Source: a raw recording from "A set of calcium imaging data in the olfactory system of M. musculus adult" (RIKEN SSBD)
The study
In vivo two-photon GCaMP imaging of the adult mouse olfactory system (sensory neurons, their axon terminals in glomeruli, mitral/tufted cells), comparing activity during different nasal airflows and during odors at several dilutions.

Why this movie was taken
It is one of many trials collected to compare odor activity under periodic and continuous airflow. It shows the olfactory bulb of a living mouse, labelled as mitral/tufted cells (dendrites in glomeruli, inferred). GCaMP (variant not recorded) brightens when calcium rises. Odor: octylamine 1:100; airflow: one artificial sniff per 0.6 s (both inferred from labels, the airflow also from signals). Stimulus times are not recorded; odor onset near 54 s is inferred from other sampled trials of the series. Both panels show the same 509 x 24 µm strip (0.66 µm per displayed pixel). Top: gray fluorescence, lightly smoothed. Bottom: dF/F against the mean of 47-52 s, 4 µm blur: black no change, red +30%, yellow +80%, white +150% or more, blue -25%, cyan -50%. 207 frames, 0.106 s apart, each the mean of 3 scans, cover 47.0-68.8 s of a 76 s recording. No motion or bleaching correction; detector offset not subtracted.

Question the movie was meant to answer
Does the calcium signal change along the strip around the odor period under periodic airflow, and if so where, when and in which direction?

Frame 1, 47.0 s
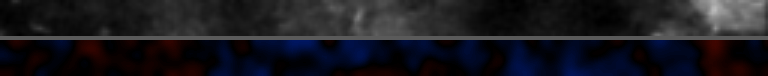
Mitral and tufted cells, the output neurons of the olfactory bulb, are being filmed here, most likely through their dendritic tufts in glomeruli. Each glomerulus gathers axons from sensory neurons that share one odorant receptor. Those axons release glutamate onto the tufts, while periglomerular and granule interneurons inhibit the output cells, so an odor can raise calcium in some glomeruli and lower it in others. Sensory neurons are also known from other work to respond to airflow pressure, so each artificial sniff, about every 0.6 s, may drive a rhythm even without odor. The trial asks how octylamine, probably arriving near 54 s, changes activity on top of that rhythm.

For now the bulb is at its pre-odor baseline. GCaMP fluorescence is strongest in a patch at one end of the strip and moderate in a broad mid-strip region, with dim tissue between them; these are probably separate glomerular neuropils, although resting brightness also depends on expression and depth. Calcium departs only weakly from the baseline mean, slightly below it over much of the middle and slightly above it in patches toward both ends. One frame cannot tell whether this reflects a sniff phase, spontaneous activity or noise.

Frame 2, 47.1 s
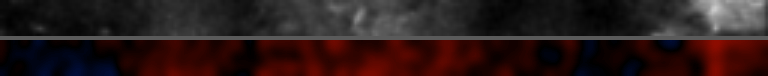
Calcium has risen together in the mid-strip neuropil and the bright end patch within about 0.1 s, before any odor is expected. Much of the middle goes from slightly below baseline to roughly 5-13% above it, and the edge of the bright patch climbs a little further. A dimmer neuropil between the middle and the far end rises weakly as well. Tissue at the far end itself stays within its noise, so the rise is not uniform along the strip.

A rise this fast and shared by separate regions fits a volley of sensory input from one artificial sniff: receptor axons driven by airflow would release glutamate onto many tufts nearly at once. The regional difference could reflect glomeruli with different airflow sensitivity or sniff phase. This is still a guess from one step. A small axial movement of the brain could also brighten several regions together, although the bright structures show no clear sideways shift. Repetition about every 0.6 s would support a sniff-locked rhythm, though movement could share that timing.

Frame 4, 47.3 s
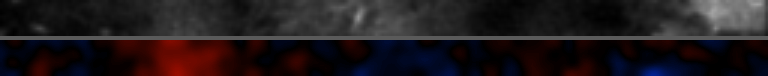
The shared rise in the mid-strip neuropil and bright end patch lasts about 0.2 s, then ends abruptly: within one 0.1 s step both return to near baseline, with parts of the middle slightly below it. In that same step a dimmer neuropil, between the middle and the far end, climbs to roughly 10-15% above baseline. It had been weakly raised, then near baseline, so this could still be flicker.

If the changes are neural, these glomeruli may follow different phases of the artificial sniff, because their receptor axons respond to airflow at different delays or because local inhibition shapes their timing. The dimmer neuropil could equally be active on its own, without regard to the sniff. The speed of the fall does not settle whether it is calcium. The GCaMP variant is not recorded, and GCaMP6f for one can lose half its signal in about 0.07 s at body temperature in vitro, although dendritic transients last longer (PMC5138832). Slight axial brain movement could brighten one region while dimming another, even though the bright structures keep their places. Less than one sniff cycle has passed, so neither a rhythm nor a phase order is established.

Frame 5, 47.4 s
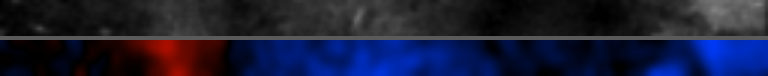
Fluorescence in the mid-strip neuropil and bright end patch has dropped well below the baseline mean, while the dimmer neuropil between the middle and the far end stays raised. The middle now lies roughly 10-18% below baseline and the bright patch about 20% below, having been near baseline 0.1 s ago. The raised neuropil holds up to 20% above over a narrower area, so its rise has outlasted one frame and looks less like flicker.

If this is neural, the middle and the patch are probably between volleys of sensory input, while the dimmer neuropil either follows another sniff phase or is active on its own. A value below baseline need not mean inhibition: the reference averages many sniffs, so the trough of any rhythm falls below it. The fall is fast but not beyond a quick GCaMP. Axial brain movement could also darken separate regions together, yet tissue at the far end keeps its brightness in the same step, so a shift of the whole strip through focus would be a poor fit. A return near 47.7 s would support a sniff-timed cycle, but would not by itself separate the two causes.

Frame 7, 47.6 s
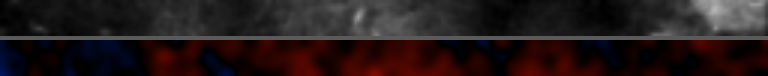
The mid-strip neuropil and the bright end patch have recovered from their trough, about 0.5 s after their first rise and close to the expected return. They stay below baseline for about 0.2 s, with the patch beginning to recover first. Within the last 0.1 s the middle climbs to roughly 5-10% above baseline and the patch to just above baseline. Tissue at the opposite end again does not follow, staying within its noise. A repeated pattern at nearly the sniff interval makes a sniff-timed rhythm more likely, probably a new volley of receptor-axon glutamate onto the tufts, though one cycle is thin evidence.

The dimmer neuropil falls back almost to baseline before the middle rises, and is now weakly raised alongside it. That weakens the idea of strictly opposite phases; a shifted phase, or activity independent of the sniff, remains possible. GCaMP can brighten this fast, and axial movement paced by airflow is still an alternative for the two regions that swing together.

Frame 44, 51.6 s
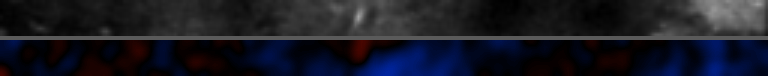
The output neurons' dendrites remain in their pre-odor state, with the same glomerular neuropils at similar resting brightness about 4 s on and no sustained rise or fall. The mid-strip and bright end patch still cycle together: roughly 13-20% below baseline near 51.0 s, about 10-15% above by 51.3 s, and falling again at 51.6 s. The spacing of 0.6 s matches the artificial sniff. In two companion trials under continuous airflow the same neuropils lack this swing, so the airflow pulses pace it.

The dimmer neuropil rises while the middle is low, at 51.1 s, then again alongside it at 51.4 s, after a longer rise near 50.1 s. These rises keep no fixed place in the sniff, so this neuropil is probably firing in irregular bouts of its own rather than in a shifted phase. A small bright process in the middle fades at the trough and returns within 0.1-0.2 s, which calcium in that process would also produce. Small bright spots at the far end keep their brightness through the sniff, and nothing shifts sideways by more than a fraction of a micrometre. Movement is therefore an unlikely main cause, and the rhythm is probably airflow-driven calcium. An odor response would need to outlast or exceed this swing.

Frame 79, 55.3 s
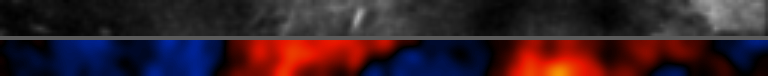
Octylamine has probably reached the receptor axons. The output cells' dendrites show a burst of calcium far beyond the pre-odor swing, close to the inferred odor onset. At 54.6 s the strip is still near or slightly below baseline. The bright end patch then leads, nearly doubling within 0.1 s. The half of the middle away from the patch peaks at +150% or more near 54.8-54.9 s. A separate neuropil in the dim gap between the middle and the patch, almost silent until now, follows at about +80% by 55.0 s. The irregular dim neuropil on the far-end side does not join, and the far end itself sinks about 6% below baseline as the burst unfolds.

Staggered onsets, sharp borders and oblique processes brightening in place make movement an unlikely main cause. Probably one odor-laden sniff drives glomeruli whose receptors differ in sensitivity or delay. The patch is back at baseline by about 55.2 s, perhaps cut short by periglomerular inhibition, while the responding middle and the gap neuropil are still about 20-50% up at 55.3 s. The half of the middle nearer the patch rises only to about +20% and is already below baseline, so the middle probably holds more than one glomerulus.

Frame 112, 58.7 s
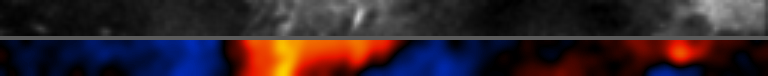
Octylamine now drives the output neurons sniff by sniff rather than in a single burst, and the glomeruli handle that drive differently. In the latest cycle the bright end patch again leads, climbing from slightly below baseline at 58.2 s to about +80-90% at 58.4 s, then returning to baseline by 58.7 s. The responding mid-strip neuropil peaks about 0.1 s later, near +130% in its strongest part, and stays about 15-40% up even in its trough. Its calcium probably does not clear before the next volley of glutamate, whereas brief input or periglomerular inhibition may empty the patch each time.

The neuropil in the gap between the middle and the patch answered only the first odor-laden sniff. It was below +10% by 55.6 s and has stayed weakly raised or near baseline since, perhaps through receptor adaptation or rapid inhibition. The half of the middle nearer the patch barely exceeds baseline at its peaks. A small spot beside the patch stays raised throughout, possibly a separate dendrite or cell.

The far end holds about 5-9% below baseline. It stepped down within about half a second of the first burst, and does the same in companion trials under either airflow, so odor-linked suppression, by inhibition or by loss of ongoing input, fits better than bleaching or focus drift.

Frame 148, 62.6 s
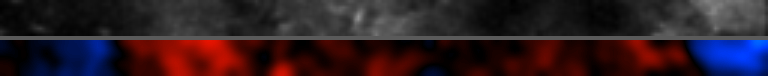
Octylamine's strong drive has ended, leaving the output neurons in a changed state. The tenth and last large volley comes at about 60.3 s. By 61.2 s the mid-strip neuropil is back near baseline and then cycles between roughly 10% below and 15% above, close to its pre-odor swing, so airflow input alone could now pace it.

The end of the drive has its own responses. The half of the middle nearer the patch, which hardly followed the odor, flashes to about +23% near 60.8 s. The neuropil in the gap then rises to about +15% at 61.0 s and fades slowly. Release from inhibition could cause both.

The bright end patch has become suppressed throughout the cycle, about 15% below baseline at its sniff peaks and 30% or more at its troughs, up to 40% in places. Lingering inhibition from periglomerular or granule cells, or weaker glutamate release from adapted receptor axons, could cause this; in other work, output-cell calcium suppression usually comes with reduced glutamate input (PMC8059884). Companion trials show the same undershoot after odor, so focus drift is unlikely.

The dim neuropil on the far-end side, which showed irregular bouts before odor, brightens to about +20-25% by 62.6 s, starting while the mid-strip is low. It did not rise with the previous mid-strip peak, so this is probably another bout of its own.

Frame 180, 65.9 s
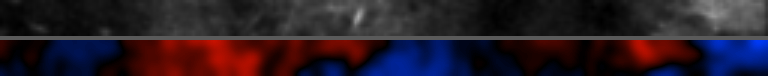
The output neurons' airflow rhythm is growing again about 3 s later, and the bright end patch is emerging from its suppression. The patch now swings from roughly 12-18% below baseline to about 5-10% above, close to its pre-odor range. Recovery argues against bleaching or permanent focus drift, and fits fading inhibition or receptor axons recovering from adaptation.

The mid-strip neuropil, climbing since about 63.2 s, peaks at about +30%, and +50% in its strongest part, as the patch peaks. This is above its pre-odor swing but far below its odor response. Its side toward the patch dips below baseline between peaks, while the other side stays weakly raised. Residual octylamine or rebound excitability could strengthen each volley.

The dim neuropil on the far-end side has a stronger bout, about +34% near 64.5 s, lasting roughly half a second while the middle passes through its own peak. Its later, weaker rise of about 15% spans both trough and peak of the mid-strip. It therefore still keeps no fixed sniff phase, and spontaneous or centrally driven activity is more likely than a delayed airflow input.

The far end remains about 5-6% low, a slow recovery from the drop that began with the odor.

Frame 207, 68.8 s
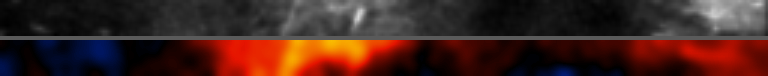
The output neurons' rhythm has grown beyond its pre-odor size instead of settling back, so the strip is still in a changed state well after the strong octylamine drive. The mid-strip neuropil peaks near +45% on average and +70% in its strongest part, and stays roughly 15% up over much of its core even in its trough. The bright end patch peaks at about +30% and dips only about 7-13% below baseline, so its suppression has lifted and slightly overshot.

The dim neuropil on the far-end side has another strong bout, reaching about +40-50% at 68.4 s while the middle is low, and is near baseline when the middle peaks at 68.7 s. The mid-strip trough at 67.8 s brought no such rise, so this is again an isolated bout rather than an alternation within each sniff. The strip's clearest recurring pattern is the mid-strip and patch swinging together every 0.6 s.

Rebound from inhibition, recovering receptor axons or lingering odor could each strengthen the volleys. Companion trials, under either airflow, show the same late mid-strip rise, and bright spots elsewhere in the strip are back at their pre-odor brightness, so a slow focus shift is a poor explanation. The far end has almost recovered its baseline.

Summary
Mitral and tufted cells receive glutamate from receptor axons in glomeruli, while local interneurons shape their output. Before odor (47-54.6 s), the presumed dendritic tufts in the mid-strip and bright end patch followed a 0.6 s rhythm within roughly ±20%. Companion trials under continuous airflow lack it and stationary bright spots in the strip do not share it, so it is probably airflow-driven input. A dim neuropil on the far-end side was active in irregular bouts instead.

Near 54.7 s, probably as octylamine arrived, calcium rose abruptly. The bright end patch led and nearly doubled, and the responding mid-strip reached +150% or more. A neuropil in the gap between them followed at about +80%, but only for the first sniff. The mid-strip and patch then gave ten sniff-spaced peaks until about 60.4 s, with little decline after the first. The far end dropped about 5-9%.

When the drive stopped, the mid-strip half nearer the patch flashed briefly, the gap neuropil rose weakly, and the patch fell to 15-30% below baseline or lower. From about 63 s mid-strip calcium climbed again and was still high at 68.8 s, while the patch recovered to slightly above baseline.

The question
Yes, the signal changes, and the movie answers this clearly for the main response. Calcium increases from about 54.7 to 60.4 s in the end patch and in the mid-strip half away from it, far beyond the pre-odor swing. The gap neuropil increases only around 55 s. The far end decreases, and companion trials show the same drop at odor onset, so bleaching or drift is unlikely.

Later changes are also clear in direction: the end patch is suppressed from about 60.7 s to 65 s, and the mid-strip is raised again from about 63 s. Both recur in the three companion trials. Their causes stay open. Odor timing is inferred and the detector offset makes percentages approximate. In the two continuous-airflow trials the mid-strip averaged about +13 to +19% during odor, against +44 to +52% in the two periodic ones, and the patch fell slightly below baseline after a brief onset response.

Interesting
1. A second mid-strip rise begins about 2.5 s after the strong drive ends, and its troughs fill in, so this state looks more tonic. It appears in all four trials, under either airflow. Persistent activity after odor is known in the mouse bulb (PMC13066794), but rebound excitability and residual odor remain possible. I am confident of the signal but not the cause. Repeat with blank trials and a photoionization detector.

2. The end patch swings in step with the mid-strip before odor, leads it by about 0.05 s during odor, empties between sniffs and is later suppressed, while the mid-strip core stays raised. Glomeruli may differ in receptor-axon adaptation or interneuron inhibition. I am confident of the difference, not its mechanism. Image receptor axons and output dendrites together, and block GABA receptors locally.

3. Some tissue ignores the sniff. The far end steps down with odor and recovers over several seconds, and the dim neuropil beside it fires irregular bouts, up to about +40-50% at 68.4 s, before and after odor. Sustained suppression and spontaneous or centrally driven activity are likely readings. I am fairly confident of both patterns. Record more blank trials and silence centrifugal input.

